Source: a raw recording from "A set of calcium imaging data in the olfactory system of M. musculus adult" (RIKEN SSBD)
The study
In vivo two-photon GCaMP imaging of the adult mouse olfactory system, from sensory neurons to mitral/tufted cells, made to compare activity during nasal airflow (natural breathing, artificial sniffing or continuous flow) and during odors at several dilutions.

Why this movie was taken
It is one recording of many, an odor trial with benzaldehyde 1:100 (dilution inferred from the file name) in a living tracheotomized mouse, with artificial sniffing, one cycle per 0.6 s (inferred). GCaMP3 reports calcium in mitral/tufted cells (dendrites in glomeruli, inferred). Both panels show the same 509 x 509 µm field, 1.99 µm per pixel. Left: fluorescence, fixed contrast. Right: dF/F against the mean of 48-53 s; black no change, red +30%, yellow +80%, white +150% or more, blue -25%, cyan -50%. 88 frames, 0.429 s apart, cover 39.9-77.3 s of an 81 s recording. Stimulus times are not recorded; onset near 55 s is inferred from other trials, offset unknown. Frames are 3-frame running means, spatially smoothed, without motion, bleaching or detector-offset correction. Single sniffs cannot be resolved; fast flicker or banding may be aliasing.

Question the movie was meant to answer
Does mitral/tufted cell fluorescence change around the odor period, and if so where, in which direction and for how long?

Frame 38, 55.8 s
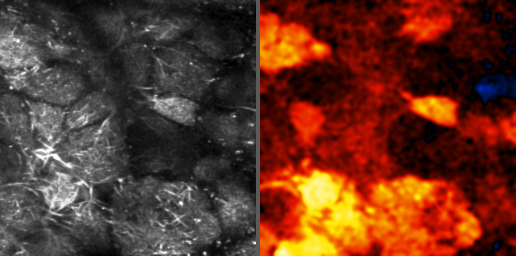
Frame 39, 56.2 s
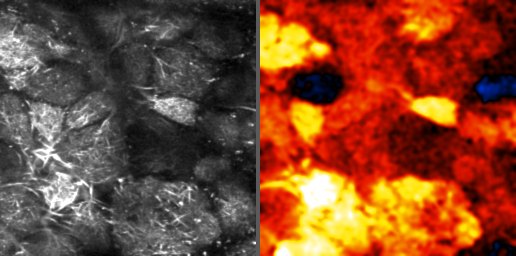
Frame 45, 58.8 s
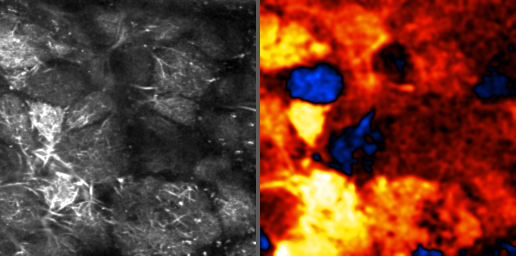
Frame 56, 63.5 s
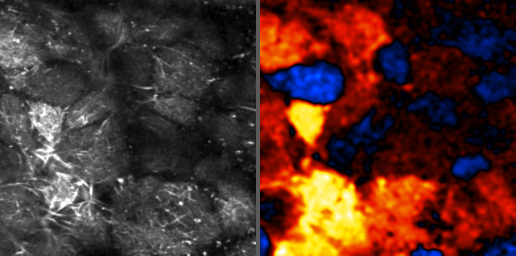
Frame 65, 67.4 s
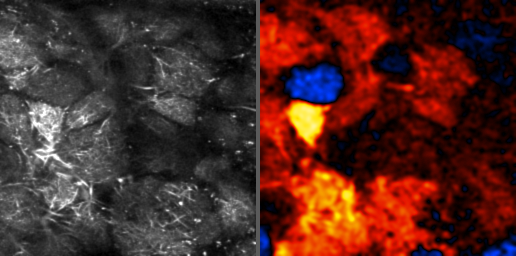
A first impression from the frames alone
Suppression that drops to a flat floor and ignores odor offset. Frames: after a rise of about 10% at 55.4 s, these tufts fall within their own outline to nearly 20% below reference by 57.1 s. They stay at almost that depth to 77.3 s, through the abrupt 67.4 s network change and the wedge's slow return to baseline. Earlier notes: the 1.5 s aliased rhythm nearly vanishes there, and repeat trials agree. Inference: graded lateral inhibition from the excited neighbours should relax as they decay, but this dimming does not. The flatness suggests that sniff-driven activity is fully silenced and calcium rests at its minimum. A lasting loss of sensory drive, for example receptor antagonism or desensitisation by retained odor, would fit at least as well as local inhibition. In other mice, suppressed mitral/tufted calcium nearly always came with reduced glutamate input (PMC8059884).

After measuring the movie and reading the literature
One glomerulus goes quiet and outlasts the odor
In 3 of 3 benzaldehyde trials in one imaging field, the nerve-cell tufts of one small smell-processing unit in a mouse's olfactory bulb dimmed by about 20%, lost their sniff-linked flicker, and stayed about as dim for roughly 9-10 seconds after the odor apparently ended; the cause is untested.

The causal tests could not be run: there are no sensory-axon, glutamate, blocker, blank or dilution movies. What follows is about one glomerulus in one field, seen in 3 of 3 trials.

Mitral and tufted cells are usually nudged by every sniff. Here one glomerulus between excited neighbours stops following detectably during odor. Its tufts dim within their own outline to about -19 to -22% and are about as dim afterwards. The sniff rhythm, seen as a 1.5 s alias, falls below side-band noise during odor in all three trials, while the wedge, upper-left and big central regions keep theirs. Motion is about 0.2 px at most, the floor is well above the darkest pixels, and the texture loss is local. The three-frame averaging weakens the rhythm everywhere alike; it flatters the flatness but cannot make a local loss.

Several measurements go against the finding as written. The fall is not complete at 57.1 s (-14%) but creeps until about 61-62 s. A bump of about one point appears at 67.4-68.3 s in every trial, and afterwards the rhythm exceeds side-band noise in two of three, so lasting full silence is not shown. Two trials rise late, though their slopes partly overlap baseline drift. Rhythm loss in odor also occurs in the excited lower-right region. Above all, the late low is shared: 6 of 13 other regions sit below -5% after offset in all trials, and 5 of those 6 lose over half their rhythm power. The target seems to pass from an odor-period suppression of its own into an aftereffect common in the field.

The reader's inference is half supported. Mean and rhythm lost together suggest that sniff-driven activity nearly stops, and a stopped glomerulus must look flat. But that weakens the case against inhibition, since neighbours can decay a good deal without lifting a silenced glomerulus. Light from neighbours could hide a 3-4 point recovery, though depth and rhythm tests give it little support.

The mechanism is untested. Loss of sensory drive fits, and published dual-colour imaging finds suppressed calcium very rarely with glutamate excitation, while allowing inhibition in a few glomeruli. Receptor antagonism, desensitisation after a small first rise, and saturating inhibition would look alike. I put loss of drive just under one half and inhibition at about one third.

Suppressed mitral/tufted glomeruli are known, as is long adaptation after long odor. What remains new is narrow: rhythm below noise and near-constant depth past offset in one glomerulus. The probable source paper could not be opened, so it may already plot this.

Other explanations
1. Saturated interglomerular inhibition (about 35% as main cause). FOR: once silenced, a flat floor would ignore graded neighbour decay, so the finder's argument against it is weak. AGAINST: the low persists when whole-field dF/F is about 0. Untested.
2. Neighbour light hides a changing signal (about 25% as a minor contributor, under 5% as the whole). FOR: slow regression on the ring (slope 0.11-0.13) implies a hidden 3-4 point recovery at offset; outer 1-4 px shell falls 1.5-2.9 points. In trials 7 and 8 the core's residual fluctuation runs opposite to the wedge in odor (r -0.26, -0.19; +0.35 in trial 9), so slight cancellation is possible. AGAINST: the slow slope is confounded with the onset creep; rhythm slope on the wedge is zero or negative; deeper shells step up 0.6-1.3 points.
3. Desensitisation or depolarisation block of very sensitive sensory neurons, a form of loss of drive (about 20%). FOR: the 5-11% first rise is uniform with depth. AGAINST: the whole field rises then.
4. Motion, focus, bleaching, detector floor (under 3%): checks.
5. Sniff-rate change removing the alias (under 3%): the 0.66 Hz peak remains in the wedge in the same windows.
6. Display or averaging artefact (under 3%): the 3-frame mean weakens the rhythm about fivefold (my calculation), but equally in all periods and regions, so it cannot create a local loss. It does make traces look flatter and blurs the onset.

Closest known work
Nearest, PMC8059884 (opened): suppressed mitral/tufted calcium in 1.8% of glomerulus-odor pairs in anesthetized and 21% in awake mice, very rarely with excitatory glutamate. Same: suppressed M/T tuft calcium. Differs: passages read score suppression only to 0.5 s after offset. Left as new: one glomerulus with sniff rhythm below noise in odor and near-constant depth for about 9-10 s past offset.
PMC11908152 (opened at passages): M/T glomeruli, benzaldehyde among the odors, suppression growing with concentration. Differs: awake; persistence not covered in passages read.
PMC3578271 (opened at passages): INHIBITED calcium responses with lowered spike rate. Differs: juxtaglomerular cells.
PMC4585128 (opened at passages): reduced responses for minutes after 30 s odor, ascribed to sensory adaptation. Differs: smaller later responses, not a lowered resting signal.
PMC13116878 (opened at passages): airflow-driven basal glomerular activity that permits graded decreases. Differs: no odor floor.
PMC7335155 (opened at passages): sensory neuron antagonism in mixtures; cites Inagaki et al. 2020 on sensory neuron inhibition, not opened.
PMC3610170 (opened at passages): M/T calcium dynamics, awake and anesthetized; no matching case in passages read.

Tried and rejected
Motion, copied trials, black-level clipping: rejected. Bleed as the cause of flatness: not supported, not fully excluded. Clear late recovery in trials 7 and 8: downgraded, because baseline drifts reach +0.48 %/s. Complete silence through offset: downgraded, because rhythm exceeds side-band in 2 of 3 trials after offset. Other spots suppressed in both periods (small right-hand, bottom edge; plus one 103-pixel patch of the big region in the main trial only, -6 then -21%) reach -6 to -12% apart from that patch, and the right-hand and bottom spots keep fast variability. Ten searches found no report of the exact combination; that is a limited search.

